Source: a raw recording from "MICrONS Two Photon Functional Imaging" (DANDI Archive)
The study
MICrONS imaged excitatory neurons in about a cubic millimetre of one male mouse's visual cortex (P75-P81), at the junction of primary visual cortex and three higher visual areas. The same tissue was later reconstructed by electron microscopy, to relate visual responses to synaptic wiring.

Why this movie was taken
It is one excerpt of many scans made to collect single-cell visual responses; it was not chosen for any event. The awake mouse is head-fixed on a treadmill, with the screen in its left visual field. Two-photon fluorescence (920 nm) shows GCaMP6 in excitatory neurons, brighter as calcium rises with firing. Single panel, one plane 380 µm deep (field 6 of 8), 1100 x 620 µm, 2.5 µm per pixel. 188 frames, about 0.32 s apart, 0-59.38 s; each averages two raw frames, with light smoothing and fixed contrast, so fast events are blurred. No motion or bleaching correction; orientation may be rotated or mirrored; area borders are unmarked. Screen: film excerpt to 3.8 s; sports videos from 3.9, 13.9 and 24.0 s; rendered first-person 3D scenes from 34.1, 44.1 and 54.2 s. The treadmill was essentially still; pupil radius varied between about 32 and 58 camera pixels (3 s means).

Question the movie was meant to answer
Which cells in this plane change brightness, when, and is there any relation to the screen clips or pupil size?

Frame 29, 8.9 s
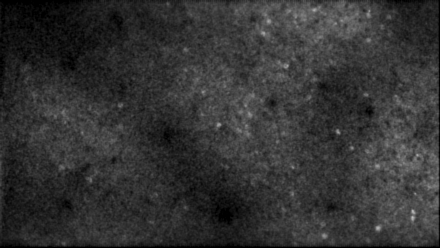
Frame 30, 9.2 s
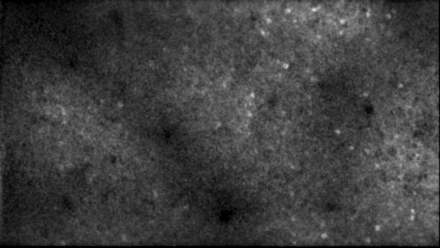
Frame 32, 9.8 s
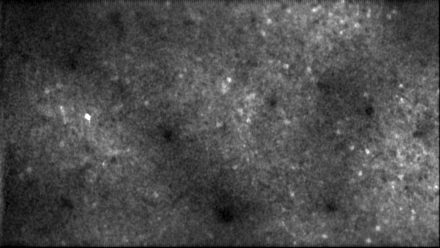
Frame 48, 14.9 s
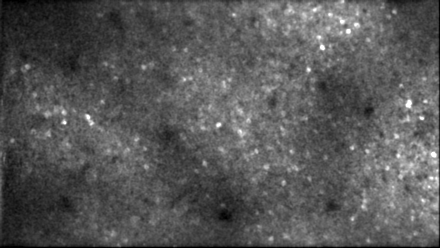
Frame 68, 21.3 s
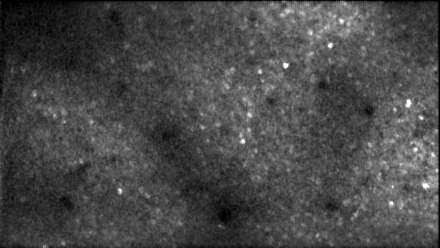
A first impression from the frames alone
Two slow plane-wide waves run opposite to pupil size, with neural activity leading. Seen: activity builds from about 8.5 s and falls by about 26 s, then builds again from about 37.5 s and falls by about 54 s, with maxima roughly 25 s apart. Both waves start and end within clips. Supplied pupil means are small in both waves and wide in the lull, and the inverse relation is stronger when the pupil is read 3 s later. Established: pupil size partly tracks arousal, and arousal can depolarise or hyperpolarise visual cortex. Inference: the still, small-pupil periods may be low-arousal episodes in an infraslow cycle that raises baseline firing. Screen brightness could also drive cortex and constrict the pupil with a delay, which would produce the observed order. With two cycles, and no such coupling in three other excerpts from this mouse, coincidence remains possible.

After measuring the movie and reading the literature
Visual cortex brightens in spells while pupil narrows
In one minute from a still, awake mouse watching videos, a millimetre-wide plane of visual cortex grew up to about twice as bright in two spells while the pupil narrowed, but none of five other one-minute movies showed this link throughout, and the cause is untested.

The test needed to name a cause, screen luminance with repeated clips, could not be run. The test of generality could, and went against the idea: none of five other whole movies shows a comparable inverse relation with pupil size (mean r 0.08, p = 0.70).

What is seen is solid. In this minute the plane brightened twice, in 32 of 32 tiles each time, by 1.5-2.0 fold. The first episode jumped between 8.9 and 9.8 s and faded from 20 s; the second rose from 37.8 s and was gone by 54 s. These are plateaus, not travelling waves; in the first, every tile rose within one frame.

It is mainly tissue fluorescence. The rise scales with local brightness, and gain doubling, motion and saturation fail. One measurement pulls the other way: the noise intercept shifts as a raised baseline would shift it, and the darkest spot climbs by 22% of the mean rise, so a pedestal of that size remains possible. Frame averaging and fixed contrast could not make such plateaus; a short excerpt could make two cycles look meaningful.

Cells are a smaller part of the story. Bright spots rise from about 19 to 54 and 66 of 760, but those spots were chosen from the brightest frames. Among 415 chosen outside the episodes, 44% and 47% gain contrast; spots picked in one episode do so in the other in 65-68% of cases. A subset joins a largely diffuse glow.

Pupil size runs opposite: r = -0.73 together, -0.91 at 3 s. Zero-lag p is 0.13; with lags allowed, 0.004. A sluggish pupil without delay fits as well as activity leading. A light-reflex model constricts too early in the first episode, but a pure 3 s delay misses the second. Both episodes cross a clip change with 3-4% steps, yet 3 of 6 clip changes bring steps of 20% or more.

In rec_15988233, 48 s of mainly drifting noise give -0.81 (corrected p = 0.024), but the window was chosen afterwards and bright cells do not follow.

The nearest paper I opened, PMC5883328, already reports that arousal can hyperpolarise visual cortex. What is left is one two-photon example. I give 0.42 to spontaneous low-arousal episodes, 0.27 to screen content, 0.24 to chance, 0.07 to technical or vascular causes. Brightening and inverse timing are seen in this minute; arousal, direction and mechanism are untested.

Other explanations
1. Screen content or luminance drives cortex and constricts the pupil, about 0.27. For: clip-locked steps at 3 of 6 changes; luminance unknown; a 0.5 s delay, 1 s filter gives r = -0.895. Against: needs bright content to start mid-clip, span a cut and end mid-clip twice; that model fits worse (rms 3.7 px against 2.6-2.7 for a sluggish pupil) and constricts too early in wave 1.
2. Chance overlap of two independent slow signals, about 0.24. For: zero-lag p = 0.13; a pupil trace from another movie reaches -0.63; five others average 0.08. Against: lag-allowed p = 0.004.
3. Technical, about 0.06. A detector-gain doubling, motion and saturation are contradicted. A pedestal could supply up to about a fifth of the rise, and the noise intercept moves that way. Laser power is not logged; alone it would not change local contrast when the offset is correct, and bright-pixel counts rise at every offset tried.
4. Blood absorption alone, about 0.01: a twofold change is judged too large (inference, not measured).

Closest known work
- PMC5883328, nearest (opened, passages). Voltage imaging in mice: arousal depolarises then hyperpolarises V1 and only hyperpolarises LM; pupil filters resemble running filters. Same: less activity with high arousal in visual cortex. Differs: voltage, mostly running, averaged data.
- PMC6458908 (opened). Prefrontal spiking coheres with pupil at or below 0.1 Hz, precedes it, and has an antiphase group. Same timescale; population appears to go with, not against, pupil size.
- PMC7758730 (opened, passages). Smaller pupil, more low-frequency power in widefield calcium; not mean level.
- PMC10089924 (opened, passages). Two-photon in visual cortex: arousal-linked neuronal component rises with dilation while stationary; opposite sign.
- PMC9950142 and PMC5519560 (abstracts only). Neuropil tracks brain state; its modulations are coherent across V1.

LEFT AS NEW: at most one two-photon example, in one minute, of plateau-like near-doubling with a small pupil while still.

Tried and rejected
- General inverse coupling in this mouse: 0 of 5 whole movies; mean r 0.08.
- Most cells join in individually: not supported; 44% and 47% of 415 independently chosen spots gain contrast. Local-contrast r with pupil: median -0.17; 22% below -0.5, 6% above 0.5.
- Activity leads pupil: not separable with 3 s bins.
- Travelling wave: not found.
- Detector gain, motion, saturation: rejected.
- Light leak as sole cause: rejected by proportional rise; a pedestal up to about 22% of the rise remains possible.
- 'No coupling in other excerpts': holds for whole minutes, not for rec_15988233 at 0-48 s.
- Literature: 9 searches found no matching report.

PROCESSING: two-frame averaging and light smoothing blur onsets but cannot create 10-20 s plateaus; contrast is fixed, so display scaling cannot either. Excerpting matters most: a one-minute window holds two cycles and invites a chance match.

CORRECTED FROM MY FIRST DRAFT: the cell counts were selected circularly, the noise-intercept shift was left out, and the title wrongly said brain surface.

